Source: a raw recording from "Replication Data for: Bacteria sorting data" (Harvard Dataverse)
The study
Group A Streptococcus is passed through a deterministic lateral displacement (DLD) device, a microfluidic pillar array that sorts particles by effective size. The deposit holds all videos and images of the bacteria in the device (device 1 of the paper) and in batch.

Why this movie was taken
It is one of several short clips of passages along pillar rows; others show two outlets and an outlet reservoir. The authors cropped it to about two pillar rows, apparently in the section with the first critical diameter (inferred from a label). Flow runs left to right. The large fixed circles are pillars; small moving objects are inferred to be bacteria or clusters. The species is non-motile, so movement is passive; whether they were alive is not recorded. Top: transmitted light (brightfield, inferred), 40X by file name. Bottom: the same frames, lightly smoothed, with static background and pillar vibration subtracted; mid-grey is no change, dark and bright are optical contrast, faint pillar outlines are artefacts. All 89 frames are kept; frame interval, scale, strain and flow rate are unknown. The source is JPEG-compressed and enlarged 2x. No stimulus is recorded.

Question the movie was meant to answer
What path does a bacterium or cluster carried by the flow take relative to the pillar rows, and how do its shape and orientation appear as it passes the pillars?

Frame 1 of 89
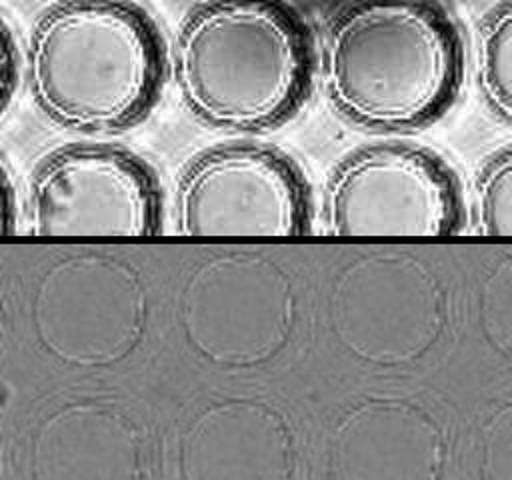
Group A Streptococcus is a non-motile coccus that divides across parallel planes. Daughters often stay joined by incompletely split wall, giving single cells, pairs, chains or, when surfaces adhere, clumps. Every movement here should therefore be the fluid carrying and turning the cells, and shape matters because it sets how close a particle's centre can come to a pillar. In DLD generally, each pillar row is slightly offset from the flow direction. Particles smaller than the critical diameter follow their streamline and periodically slip between pillars (zigzag), while larger ones are pushed off each pillar and stay in their lane (bump mode). A chain complicates this, since its effective size depends on whether it lies along the flow or tumbles in the shear beside a pillar. The clip tests which path a passing particle takes and how it is oriented.

At this moment the lane between the two rows is almost empty. One compact object, probably a bacterium or small cluster, is just entering from upstream, seen in the subtracted view as a dark body with a bright fringe cut off by the field edge. Its shape and cell number cannot yet be judged. A dark speck farther downstream in the lane nearly vanishes after subtraction, so it is probably stuck material, not a travelling cell.

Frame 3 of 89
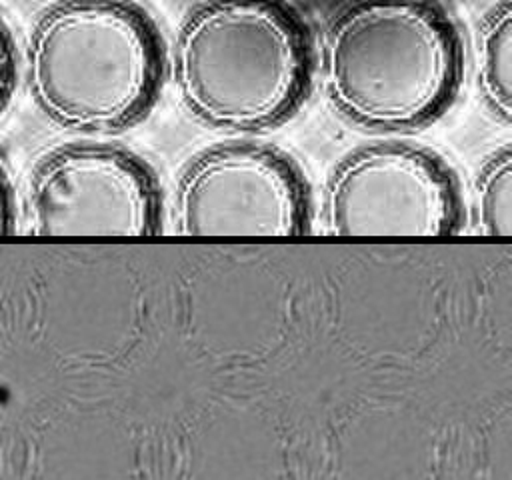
The particle is being carried passively into the lane, and more of its body has come into view with each frame. In the subtracted view it has gone from a faint sliver to a compact, dark, roughly rounded body at the upstream edge. It has advanced by less than its own apparent width over two frames. It sits in the open space between four pillars, where fluid generally moves more slowly than in the narrow gaps, which may contribute to this small step, though the actual speed is unknown.

The visible part lies slightly nearer the lower row than the upper one, with no sideways drift yet, so bump and zigzag paths both remain possible. The deeper contrast and weaker fringe probably reflect more of the body entering view, but a change in focal height or rotation could contribute. A compact cluster, or a chain seen partly end-on, would both fit. The downstream speck has stayed put, supporting the earlier reading of stuck material.

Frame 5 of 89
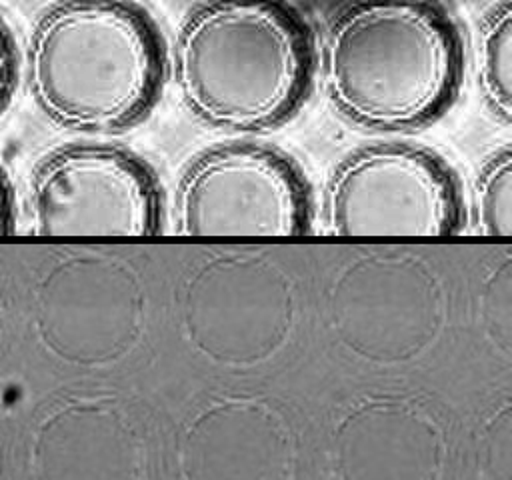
The particle is now almost wholly inside the lane, and its outline suggests a short oval rather than a sphere, which favours a pair, short chain or small clump, or two bodies overlapping, over a lone coccus. Its long axis lies oblique to the flow, with the downstream end tipped toward the upper row. Its lower upstream end still reaches the field edge, so this may be its entry orientation rather than a fresh rotation, and individual cocci are not resolved.

The fluid carries it downstream in small, fairly even steps, still with no clear sideways drift. It travels roughly level with the crown of the next lower-row pillar, so it must soon either rise with the streamlines converging into the gap between the rows or slip down between lower-row pillars. Staying in the lane would be compatible with bumping, but passing one pillar would not prove it, because zigzagging particles also stay in a lane for several pillars.

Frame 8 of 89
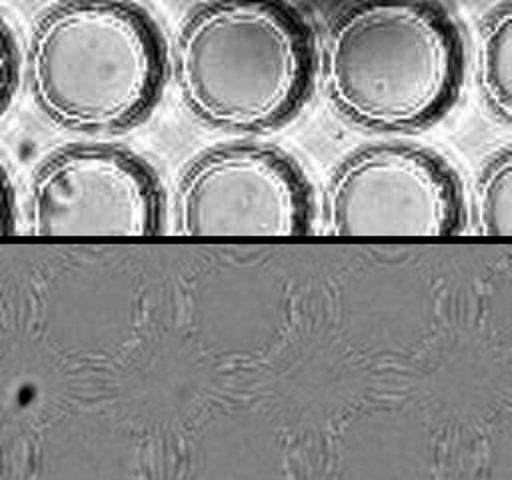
The flow is carrying the particle across the mouth of the opening between two lower-row pillars, and so far it has not been drawn down. It keeps its height in the lane while advancing by about one body length over three frames, in similar small steps. It is still slightly below the crown of the pillar ahead, so the choice between rising past it and slipping down remains open.

The body now looks clearly elongated, about one and a half times as long as wide, with a tapered lower upstream end that has just come into view. That supports a pair, short chain or small clump, though two overlapping bodies would give the same outline. It lies steeply across the flow, at roughly 60 degrees, and this angle has hardly changed since it came fully into view. The slow, spreading fluid here could swing an elongated body crosswise, but no such turn is visible yet; the particle simply arrives in this posture.

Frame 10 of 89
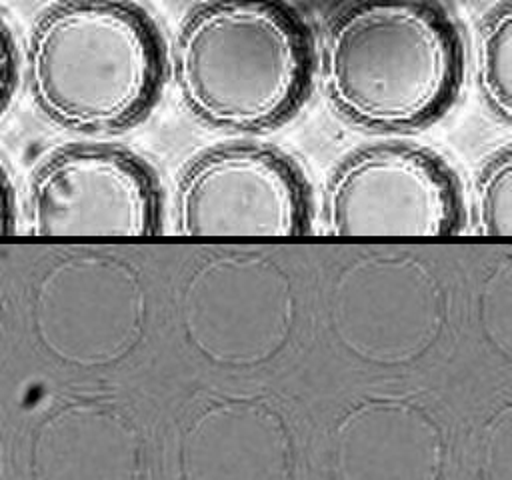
The particle is now being turned toward the flow as it reaches the upstream shoulder of the lower-row pillar. Its long axis leans progressively downstream, from roughly 65 to 55 degrees in two frames, with the upper end leading and the lower end trailing. That is the turn expected where fluid speeds up and converges toward the narrow gap, because stretching pulls elongated bodies into line. Faster flow farther from the lower pillar would also push the upper end ahead, and the two effects cannot be separated here.

The dark body also looks longer, its length-to-width ratio rising from about 1.5 to 1.8. A pair, short chain or small clump tilting into the focal plane would lengthen this way; so would two overlapping bodies starting to slide past each other, with the upper one ahead. It keeps advancing in small steps and barely rises. Having crossed most of the opening without being drawn down, it now seems more likely to go over this pillar, but its centre is not yet clear of the crown.

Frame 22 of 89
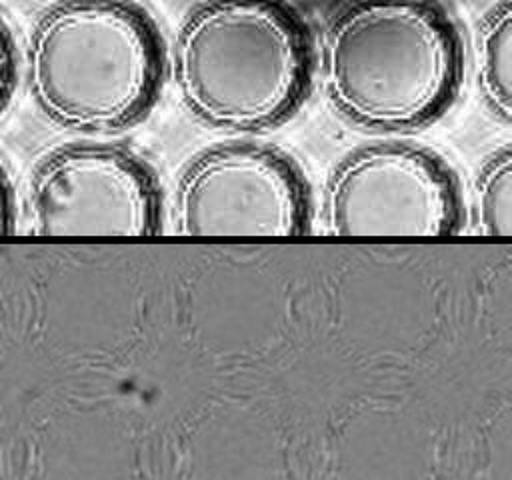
The dark outline has resolved into two bodies as it went over the lower-row pillar instead of slipping down before it. Both have kept the lane for this pillar. They take longer steps in the narrow gap, as expected where fluid squeezes through, then shorter ones as they reach the pillar's downstream shoulder.

The line joining them keeps turning the same way: by frame 16 it lies along the flow, and by frame 22 the leading body sits nearer the lower row. Shear beside the lower pillar would turn a linked pair like this, and streamlines curving down behind the pillar would add to it. Two unattached bodies sliding past each other would look the same.

Their spacing is widest near frame 19, inside the fast gap, and slightly shorter again by frame 22, with almost no contrast between them. This rather favours separate bodies or a slack link over cells pressed together, though single cocci remain unresolved and the paler look in the gap could partly be focus.

A faint third body, probably an out-of-focus bacterium or cluster, now follows upstream. One pillar still cannot separate bumping from zigzagging.

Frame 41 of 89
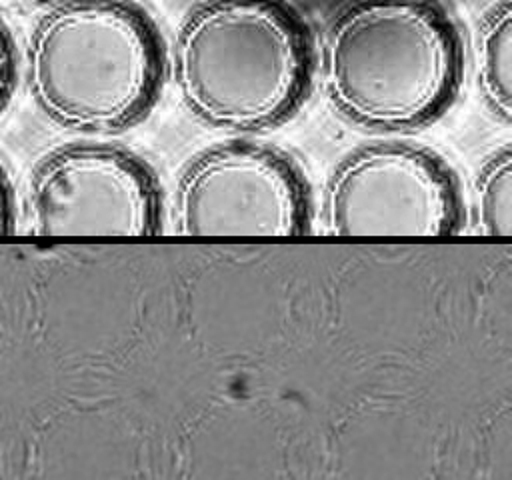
The two bodies carried over the first pillar have drawn much farther apart. Through the next opening they lie along the flow at a nearly constant spacing, until about frame 31. The leader then enters the narrow gap first and pulls ahead while the trailing body is still in slow fluid, and their spacing grows about two and a half times. It levels off near frames 39–41, as the trailing body also speeds up. Staggered acceleration of two unattached particles would explain this. An unresolved flexible link stretched taut is possible, but division is not needed.

The leader also fades in the gap and emerges as a thin, curved streak: a short chain, or more than one small body travelling close together. Differing depths could add to the speed difference. The streak now bends down behind the second pillar, while the compact body dips in the opening and rises to that pillar's crown, still in its lane. Bumping is not yet proven.

The faint follower keeps pace. A larger object, probably a cluster, enters the neighbouring lane from about frame 34, with a smaller body behind it.

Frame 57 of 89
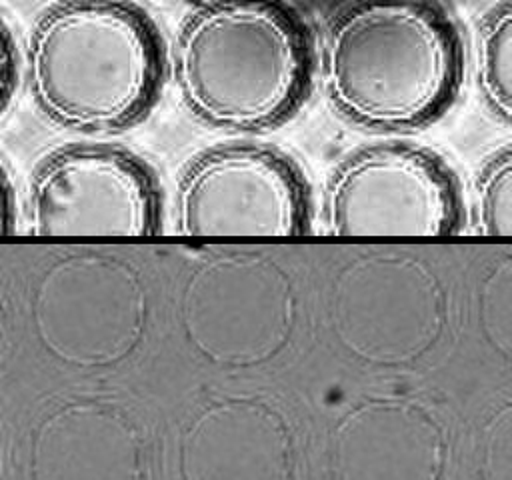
The leader is not one body: in the third opening its curved streak resolves into two spots, clearly by frame 46, so three bodies now travel in file. All three behave like particles moving through alternating fast and slow fluid. Since frame 41 the compact body has cleared the second lower-row pillar, closing on the leader while the leader slowed in the opening. By frame 48 their spacing has roughly halved, then it more than doubles as the leader accelerates into the next gap. The foremost spot does the same ahead of the leader: their separation more than doubles between frames 46 and 55 as it enters the gap first. Such reversible stretching weakens the taut-link idea, although slack connections too thin to resolve remain possible.

The leader is now just past the third pillar's crown, so its bend at frame 41 was only a dip within the lane. The compact body rides low, nearing the third pillar, with no zigzag yet; bumping remains unproven.

In the neighbouring lane, the cluster travels about one and a half times as far as the compact body, probably because it rides in faster fluid farther from the walls.

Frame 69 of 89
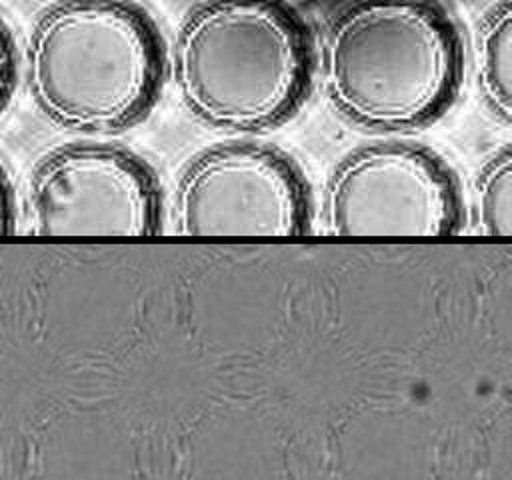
The compact body has now passed its third lower-row pillar without slipping down, which fits bumping. Zigzagging still isn't excluded, because the number of pillars between slips is unknown. Its steps lengthen over the crown, and it leaves the gap at almost the same height. It looks rounder than the dark outline that met the first pillar, mainly because that outline probably included the leader as well.

The spacing to the leader widens, then shrinks again as the leader slows in the opening, repeating the staggered-flow pattern. It does not fall back fully: it is about twice what it was in the previous opening. The leader is therefore truly faster, and it now rides a little higher than it did one opening earlier, nearer mid-lane where fluid is probably quicker. A lasting gain of this kind favours unattached bodies.

The two leading spots also close up in the opening, their separation roughly halving from its peak in the gap, then holding steady from about frame 64. The foremost rises from below its partner to nearly level with it. Two free bodies on converging streamlines fit this better than a rigid pair.

The neighbouring cluster has largely left the crop; only a faint fringe, probably its edge, shows beyond the next upper-row pillar.

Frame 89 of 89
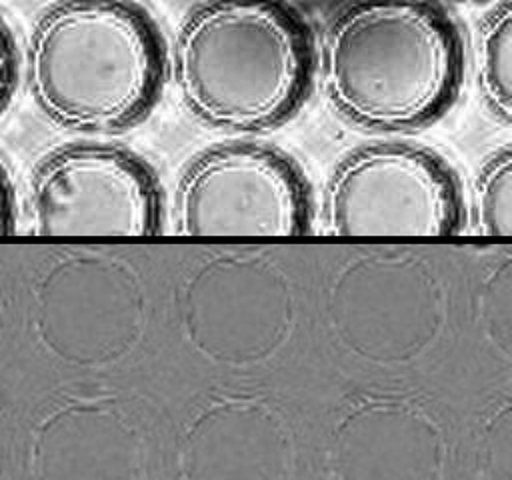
The flow has now carried the compact body across the third opening and out of view. Its path resembles the approach to the first pillar: small steps, almost no descent, then a slight rise near the fourth lower-row pillar's upstream shoulder before it exits around frame 87. At matching points in successive openings its height differs by only about a third of its width, with no steady drift toward either row. Three pillars passed without a slip remains compatible with bumping, but its passage over the fourth is unseen and a longer zigzag remains possible.

The body ends dark and obliquely elongated, upper end leading, a posture like that near frame 10. It is now alone, so it is itself probably a pair or short chain that looked round at frame 69 when turned partly end-on or out of focus. Its axis leans from steep toward the flow between frames 80 and 85, as expected where flow converges and runs faster away from the pillar.

The leader left about 14 frames earlier, well over twice its lead in the second opening, so the two were probably unattached. The neighbouring cluster reappears beyond the third upper-row pillar and slows in the opening, apparently with its smaller companion behind. A faint, probably out-of-focus body enters upstream from about frame 79.

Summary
Group A Streptococcus cannot swim, so the fluid carries and turns these presumed bacteria. Known DLD physics sets their lane through effective size: below a critical diameter particles zigzag with the flow, above it they are displaced along the pillar rows [PMC13118485]. For pairs and chains that size depends on orientation. A dark, elongated body entered steeply across the flow (frames 1–8), leaned downstream (frame 10) and lay along the flow in the narrow gap (frame 16). There it resolved into two bodies, which left over the first lower-row pillar with the leading one lower (frame 22). The leader itself proved to be two spots (by frame 46). Spacings grew in fast gaps and shrank in slow openings, but the leader also gained steadily, from about 5 frames ahead in the second opening to about 14 at exit, which favours independent particles. The compact body took about 23 frames per pillar, passed three lower-row pillars without slipping down, and left around frame 87 before passing the fourth. A larger, probable cluster in the neighbouring lane needed only about 16 frames per pillar, and faint bodies also passed. Growth, division and viability cannot be judged.

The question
Partly answered. The compact body stays in its lane, dipping slightly in openings, rising toward each crown and passing above three lower-row pillars (frames 10–22, 41–57 and 57–69). At matching points its height varies by about a third of its width, with no steady drift toward either row. That is compatible with bump mode and with the authors' label for the clip, "displaced". It does not prove it: a zigzag with a longer period would look the same, the fourth passage is unseen, and a faint, probably smaller follower holds the same lane over at least two pillars.

Orientation is clearest on approach to a pillar, where the long axis leans from steep toward the flow with the upper end leading (frames 8–16 and 80–85). The first turn involves two overlapping bodies, so only the second belongs to the compact body alone. Individual cocci are unresolved, and tilt or focus changes the outline.

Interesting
1. The dark body at frames 5–12 is probably the compact body and its leader overlapping: its total contrast matches the two together and exceeds the compact body's alone. Their spacing later changes about fourfold and does not return to its starting value. Most likely they were unattached bodies travelling close together. Flow breaking a weak cell-cell contact, or a thin flexible link, is less likely but possible. In a sister clip, a group with several lobes keeps them together past three pillars while turning, as attached cells should. Faster, higher-magnification imaging with a wall stain, at several flow rates, would distinguish these and show whether sorting alters chain length.

2. The compact body looks round near frame 69 and oblique again before exit, so it may be a pair or short chain that turns as it travels. A chain could then present a different effective width in gap and opening. I am moderately sure of the turn at frames 80–85 and unsure that it repeats at each pillar. Tracking many chains of known length in three dimensions would test this.

3. The probable cluster in the neighbouring lane travels about 1.5 times as far as the compact body between frames 41 and 57, and is similarly faster over a whole pillar period. It probably rides in faster fluid farther from walls, perhaps because its size holds it off them. One example, partly cropped, makes this tentative. Measuring size, depth and speed for many bodies, beside tracer beads, would test it.

